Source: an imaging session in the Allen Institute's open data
# Inhibitory cells in visual cortex see best while the mouse ignores the screen

This mouse divided its hour between two occupations. Sitting still, it watched flashed pictures and licked for water when the picture changed, reporting 79 of 148 changes. Five times it broke off to run, and of the 118 changes that came while it ran it reported none.

One might expect its visual cortex to have lost track of the screen during those runs. The inhibitory neurons did the opposite. Four in five became more active, their response to a single flash told the pictures apart far better, and they marked the ignored changes at least as strongly as the rewarded ones. Because the mouse kept returning to work, the session separates the quality of a cortical signal from the use an animal makes of it. It also shows inhibition organised by depth, and a response to change that remembers which pictures were shown recently.

## The circuit and the experiment

Inhibitory neurons in the upper layers of primary visual cortex come in several families. Parvalbumin cells inhibit the cell bodies of excitatory neurons, and somatostatin cells inhibit their dendrites. VIP cells mainly inhibit somatostatin cells, which inhibit them in return. Layer 1, just under the surface, has its own interneurons, many of which give prolonged inhibition to the dendritic tips of excitatory cells (Abs et al., 2018, Neuron). Visual input and signals about the animal's state converge on all of these families.

Here the calcium indicator jGCaMP8s was targeted to inhibitory neurons in general, so the families were recorded together but cannot be told apart by label. Two-photon imaging followed 492 cells at eight depths from 30 to 288 µm, about 11 times a second. Activity is given as ΔF/F, the percentage rise of a cell's fluorescence above its baseline.

The mouse, a male nearly five months old, was head-fixed on a running wheel and at the last stage of training on the Allen Institute's change-detection task. One of eight familiar natural pictures flashed for 250 ms, followed by 500 ms of grey, and repeated until another took its place. No flashes were omitted. Five minutes of grey screen came before and after the hour of work, and a short film closed the session. All measurements below come from this one session.

## 1. Running switches on most of the inhibitory population

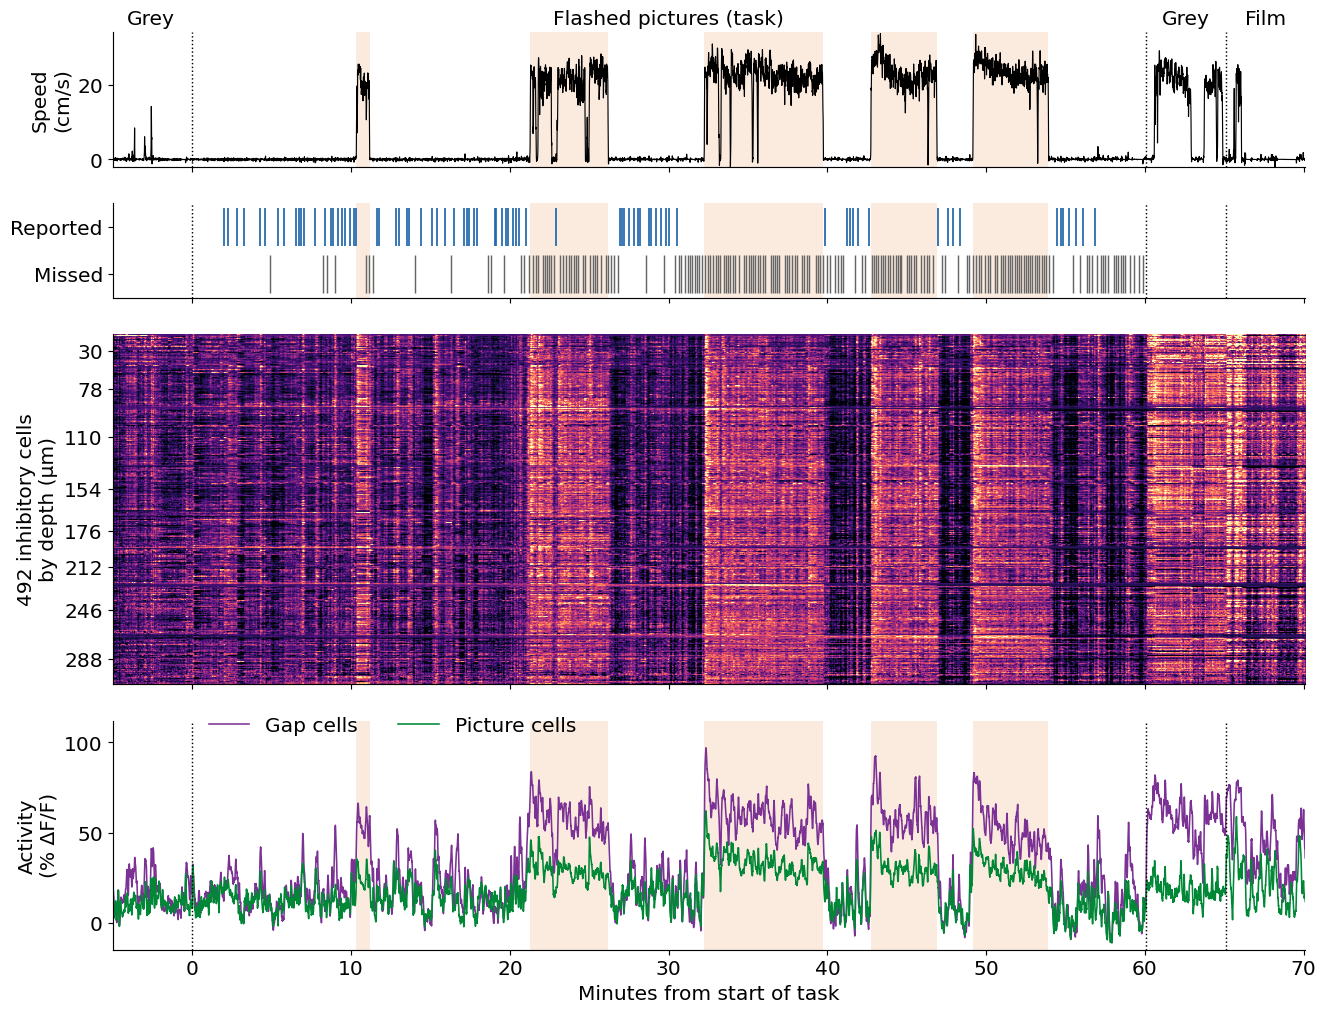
*The whole session. Orange marks the five runs during the task. The single reported change inside a shaded stretch came during a pause. Brighter rows mean more activity. The two cell groups at the bottom are described in the next section.*

The runs lasted from 50 seconds to seven and a half minutes, at about 23 cm/s, and filled 21 minutes of the hour. The mouse licked 37 times a minute while sitting and twice a minute while running, and not once in its last three runs. It had not simply drunk its fill. Licking resumed 4 to 20 seconds after every run, and from the 21st minute onward it still reported 32 of 89 changes when seated, though down from four in five earlier. It often licked too early, but its seated licks were selective: it responded to only 3 of 20 sham changes, in which the picture stayed the same.

Of the 492 cells, 399 (81%) were more active in every one of the five runs than in the sitting periods on either side. Only 7 were less active in all five. Mean activity correlated with speed at 0.80, whereas shifting the two records against each other never gave more than 0.24. Within runs, where speed varied little, the correlation was only 0.29, so the cells mostly signalled that the mouse was running.

Glow from surrounding fibres cannot explain the rise, since 346 cells still rose in all five runs with that background fully subtracted. A shift of focus is also unlikely: cells that slowly brightened during the session and cells that slowly dimmed both rose with running.

Running is known to recruit VIP, somatostatin and parvalbumin cells alike when there is something to see (Pakan et al., 2016, eLife). The probable cause is neuromodulation acting on some cells directly, with stronger local excitation carrying the rest along. More inhibitory activity therefore need not mean a quieter cortex.

## 2. Two groups of cells take turns, and their mix changes with depth

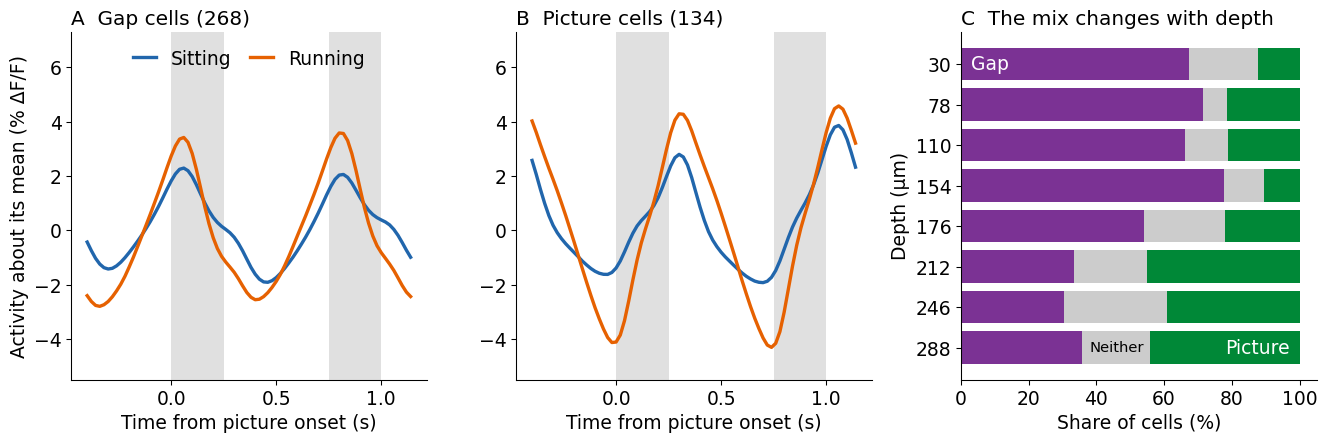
*Average activity around repeated flashes (shaded), and the share of each group at each depth.*

The commonest inhibitory cell here was one whose activity the picture interrupted. These 268 "gap cells" (54%) climbed through the grey interval, peaked about 60 ms after the picture appeared, and then fell for a third of a second or more. In 211 of them the climb was clear before the picture arrived. Another 134 "picture cells" (27%) did the reverse, rising within about 60 ms of picture onset and peaking near 290 ms, just after the picture vanished. The remaining 90 favoured neither phase, and on average gave a small bump at both the start and the end of the flash.

A cell's phase was a stable trait. Of the cells with a clear phase during sitting, more than four in five showed the same phase during running and only about one in twenty reversed. The groups are nevertheless best seen as the two ends of a continuum.

Above 200 µm, 68% of cells were gap cells and 18% were picture cells. Below it, the shares were 33% and 43%. Running lifted gap cells from 16.5% to 57% ΔF/F and picture cells from 12% to 31%. Beside these shifts the flash rhythm looked like a ripple, 5 to 10 points from trough to peak, but calcium smooths fast swings. Firing estimated from the fluorescence varied two- to threefold within each flash cycle, about as much as it did between sitting and running.

Identified VIP cells ramp between familiar pictures in this task and are suppressed when the picture appears (Garrett et al., 2020, eLife). Many gap cells are therefore probably VIP cells. They are unlikely all to be, since two thirds of the layer 1 cells behaved the same way and VIP cells are a minority there. Picture cells are plausibly parvalbumin and somatostatin cells driven by local excitatory neurons. Inhibition from picture cells onto gap cells would produce the alternation, and the ramp could be simple recovery from that inhibition, with no need for anticipation.

## 3. The pictures are clearest when they go unused

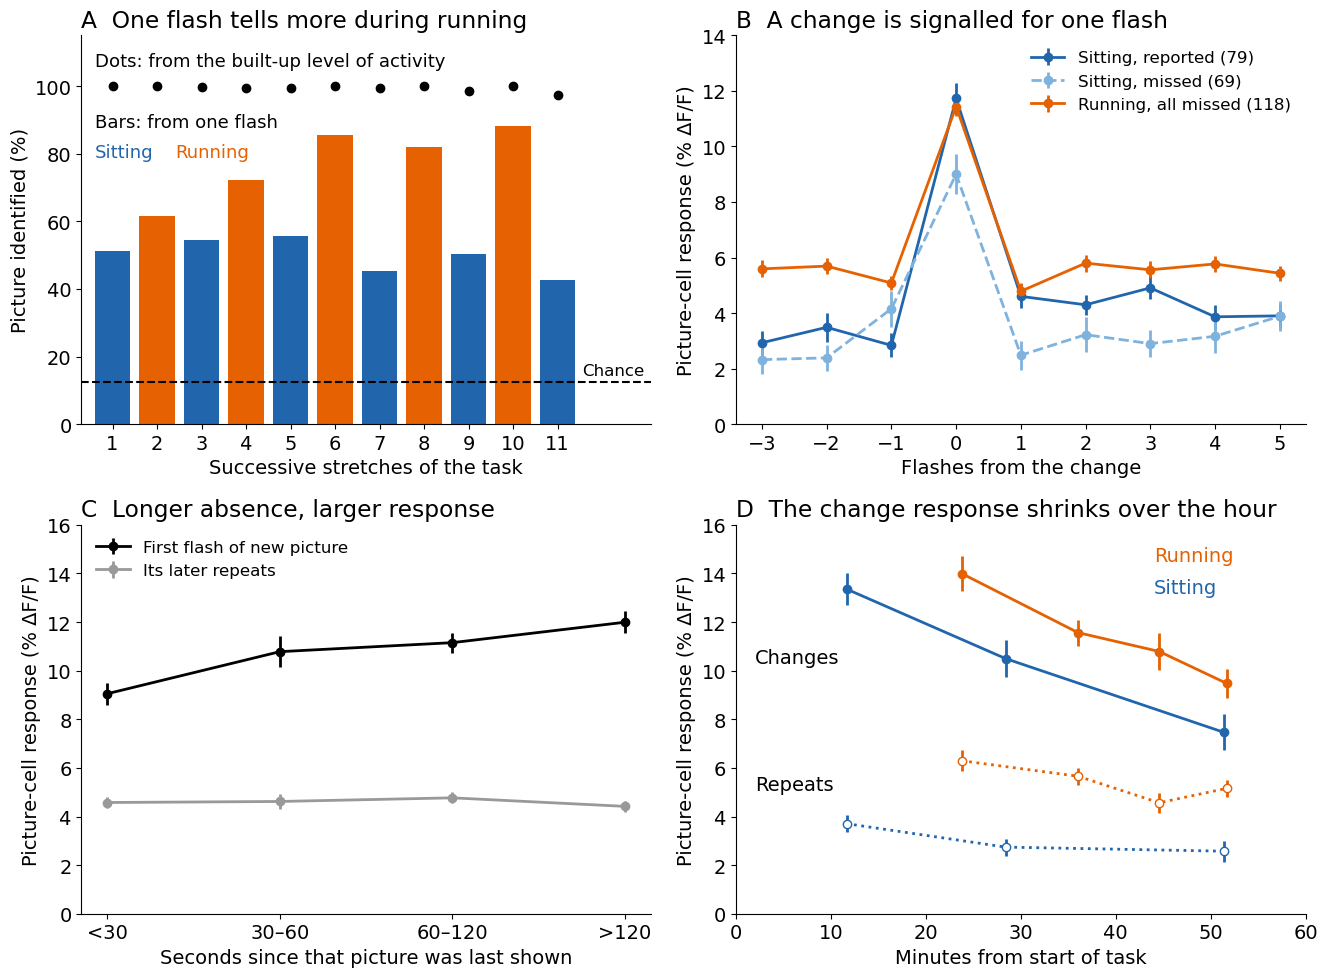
*A: how often the picture was identified from the step in activity caused by one flash (bars), or from the level built up over repeats (dots). B to D: responses of picture cells, with standard errors. Values in C are adjusted for picture, state, outcome, time in the session and number of preceding repeats.*

The step in activity caused by a single repeated flash identified which of the eight pictures was showing 81% of the time during running and 45% during sitting. Chance is 12.5%. These figures come from equal numbers of flashes in the same part of the session, judged on flashes that the readout had not been trained on. Accuracy rose at every run and fell at every stop: the five runs gave 62 to 88%, and the six seated stretches 43 to 56%.

The seated cortex still held the picture. Over about three flashes, each picture built up its own pattern of calcium levels across the population, and that pattern identified it at least 95% of the time in both states. Running made the same information available from fewer flashes or fewer cells. The levels of 20 randomly chosen cells gave 61% during running and 39% during sitting.

Two things changed together. Picture cells doubled their response to a repeated flash, and the differences between their responses to different pictures grew about 1.8-fold. Meanwhile the fluctuations that cells shared from flash to flash shrank, with the mean correlation between pairs falling from 0.054 to 0.016. Single cells did not become less variable in absolute terms. Picture cells carried most of the information in a single flash, giving 73% accuracy during running against 40% for an equal number of gap cells.

Better visual coding during running is well established in mice that have no task (Christensen and Pillow, 2022, Nature Communications). Interneurons probably inherit it from the excitatory cells that drive them. Here the improvement came even as the mouse abandoned a task that it was otherwise performing. Whether engagement itself helps is unclear, because the seated mouse rarely stopped licking for long until the final minutes.

## 4. Ignored changes are still announced

Picture cells answered a new picture with 10.5% ΔF/F during sitting, against 2.9% for the preceding repeats. The extra response began about 60 ms after the change, long before the typical lick at 430 ms, and was largely gone by the second flash. During running the same cells gave 11.4% for a change and 5.5% for a repeat. That ignored response matched the 11.7% evoked by changes that earned water. Most rewards came early, when responses were larger, and from the 21st minute onward rewarded changes evoked only 9.1%.

Across the population, one flash was enough to tell a change from a repeat 86% of the time during running and 78% during sitting. The pattern was much the same in both states, because a readout trained on the seated mouse scored 82% on the running one.

The likeliest reading is that the running mouse failed somewhere beyond this circuit, where a visual signal is turned into a decision to lick. One result leaves room for a sensory account. Because running enlarged the response to repeats, a change was only 2.1 times a repeat during running, against 3.6 times during sitting. A downstream circuit that judged ratios would find changes less striking, although that seems too little to explain a score of zero.

In the seated mouse, missed changes evoked less than reported ones, 9.1% against 11.7%. About half of that difference went with other factors, such as misses falling later in the session. The remainder was significant by some measures of the response and not by others. Neither group's activity just before a change predicted whether the seated mouse would report it.

## 5. The change response remembers a picture for tens of seconds

Adaptation looked almost complete after one flash. During running, picture cells responded about equally to the third flash of a picture and to flashes beyond the sixteenth. Yet a slower memory appeared when a picture came back after an absence.

A picture last shown under 30 seconds earlier evoked 9.1% ΔF/F. One absent for more than two minutes evoked 12.1%, a third more. Each doubling of the absence added 0.7 points (p = 0.0003), and the effect appeared separately in sitting and in running. More than half of the recovery had come by 30 to 60 seconds, and growth beyond that was less certain. The effect belonged to the first flash alone, since later repeats evoked about 4.5% however long the picture had been away. A longer series of repeats of the outgoing picture also enlarged the response somewhat. Which picture it had been, and whether the previous change had earned a reward, made no detectable difference to the group's mean response.

Over the hour, the seated change response fell from 13.3% in the first twenty minutes to 7.5% in the last twenty. Across the four long runs it fell from 14% to 9.5%. Cells of stable brightness declined as much, which argues against drifting focus. Responses to repeats fell too, by a fifth to a third, so part of the decline is general and could reflect waning motivation or a weakening indicator signal.

Depressing synapses have been proposed as the memory that solves this task (Hu et al., 2021, PLoS Computational Biology). Inputs used by the current picture weaken, and a new picture arrives through fresh ones. The present cells fit that scheme if recovery has a slow part, lasting tens of seconds or more. Longer absences also held more intervening pictures, so the memory may be overwritten by them instead of fading with time. Whether it lies in synapses onto the interneurons or earlier in the pathway is unknown.

## 6. Layer 1 marks the start of a run, and deeper cells its continuation

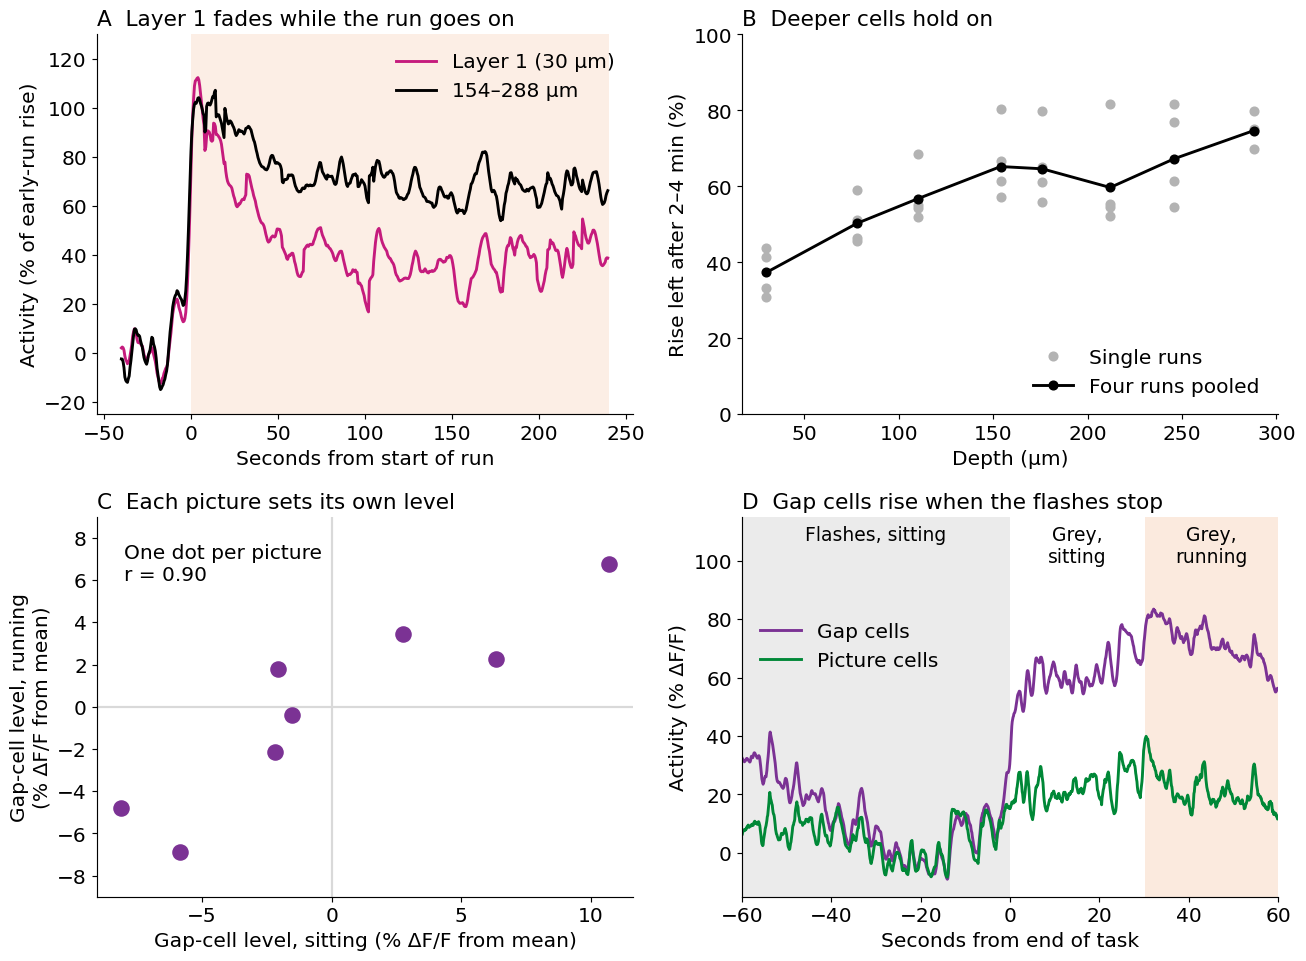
*A and B: activity during the four runs longer than four minutes. C: gap-cell activity in the grey intervals, for each of the eight pictures. D: the end of the task, a single event.*

Cells at every depth surged as a run began. Gap cells were halfway up by the time the wheel got going, and sometimes as much as 3 seconds earlier, although small wheel movements also preceded the runs. After that the layers parted.

The 49 cells at 30 µm, well inside layer 1, faded with a time constant of about 24 seconds. Two to four minutes into a run they kept only 37% of their initial rise. Cells at 78 µm, near the bottom of that layer, kept 50%, those at 110 µm kept 57%, and those from 154 to 288 µm kept 67%. The separation held in all four long runs, with 31 to 44% remaining at 30 µm and 62 to 73% in the deeper cells. Speed fell by only about a tenth over the same interval. The gradient was not merely a result of the changing mix of cells, since gap cells alone kept 43% at 30 µm and 68% deeper down.

Noradrenaline and acetylcholine fibres in cortex both become active before a mouse walks. The noradrenaline signal then decays, while the acetylcholine signal lasts throughout (Reimer et al., 2016, Nature Communications). One guess is that layer 1 cells follow the passing signal more and deeper cells the lasting one. Layer 1 cells might instead adapt more strongly to a common input. Either way, the inhibition they give to dendritic tips is probably strongest in the first half minute of a run and then relaxes, so that a long run is not one uniform cortical state.

## 7. The stream of pictures sets the level of the gap cells

Gap cells carried a trace of the current picture even while the screen was grey, perhaps partly as lingering calcium. After a change, their activity between flashes settled within a few seconds at a level characteristic of the new picture. From the 21st minute onward, the highest and lowest pictures differed by 19 points of ΔF/F during sitting and 14 during running, more than the flash ripple itself. The eight levels agreed between the two states (r = 0.90), and differences in running speed did not account for them.

Picture cells shifted in the same direction as gap cells (r = 0.88 across pictures). A simple seesaw between the groups would predict the opposite. The slow level more probably reflects a drive that both groups share, or a picture-dependent change in pupil size or arousal.

The largest sustained shift without running came when the flashes ended. The mouse sat for another 30 seconds, yet gap cells rose from 13% ΔF/F, their seated average over the last minutes of the task, to 62%. Most of the climb came in the two seconds after the final flash. The new level matched their running level, and exceeded any equally long seated stretch of the task, the highest of which reached 43%. Nearly all gap cells (98%) took part, and they were still near 45% when the mouse sat down again three minutes later.

This suggests release from suppression, and VIP cells are known to be suppressed by high-contrast stimuli (Millman et al., 2020, eLife). Two observations say that release is not the whole explanation. Gap cells barely fell when the flashes first began, from 16% in the minute before to 13% in the minute after. And they were no more active in the first two minutes of running on the grey screen than in the first two minutes of runs during the task (62% against 63%), although picture cells were less active (20% against 37%). The best guess is that the unexpected end of an hour's rhythm both lifted a suppression and aroused the mouse.

## What remains open

In this mouse, the inhibitory population carried a slow signal about behavioural state and a faster signal about pictures and their recent history. The state that sharpened the picture signal was the one in which the mouse did not act on it.

Five runs in one animal cannot show whether running displaced the task or whether losing interest led to running. No pupil record was available, so arousal and locomotion cannot be fully separated. Excitatory cells, which carry the output of this cortex, were not recorded. The names given to the two groups describe activity only. Molecular subtype is known to predict how an interneuron follows brain state (Bugeon et al., 2022, Nature), so identifying these same cells would test the guesses made here about gap cells and about layer 1.

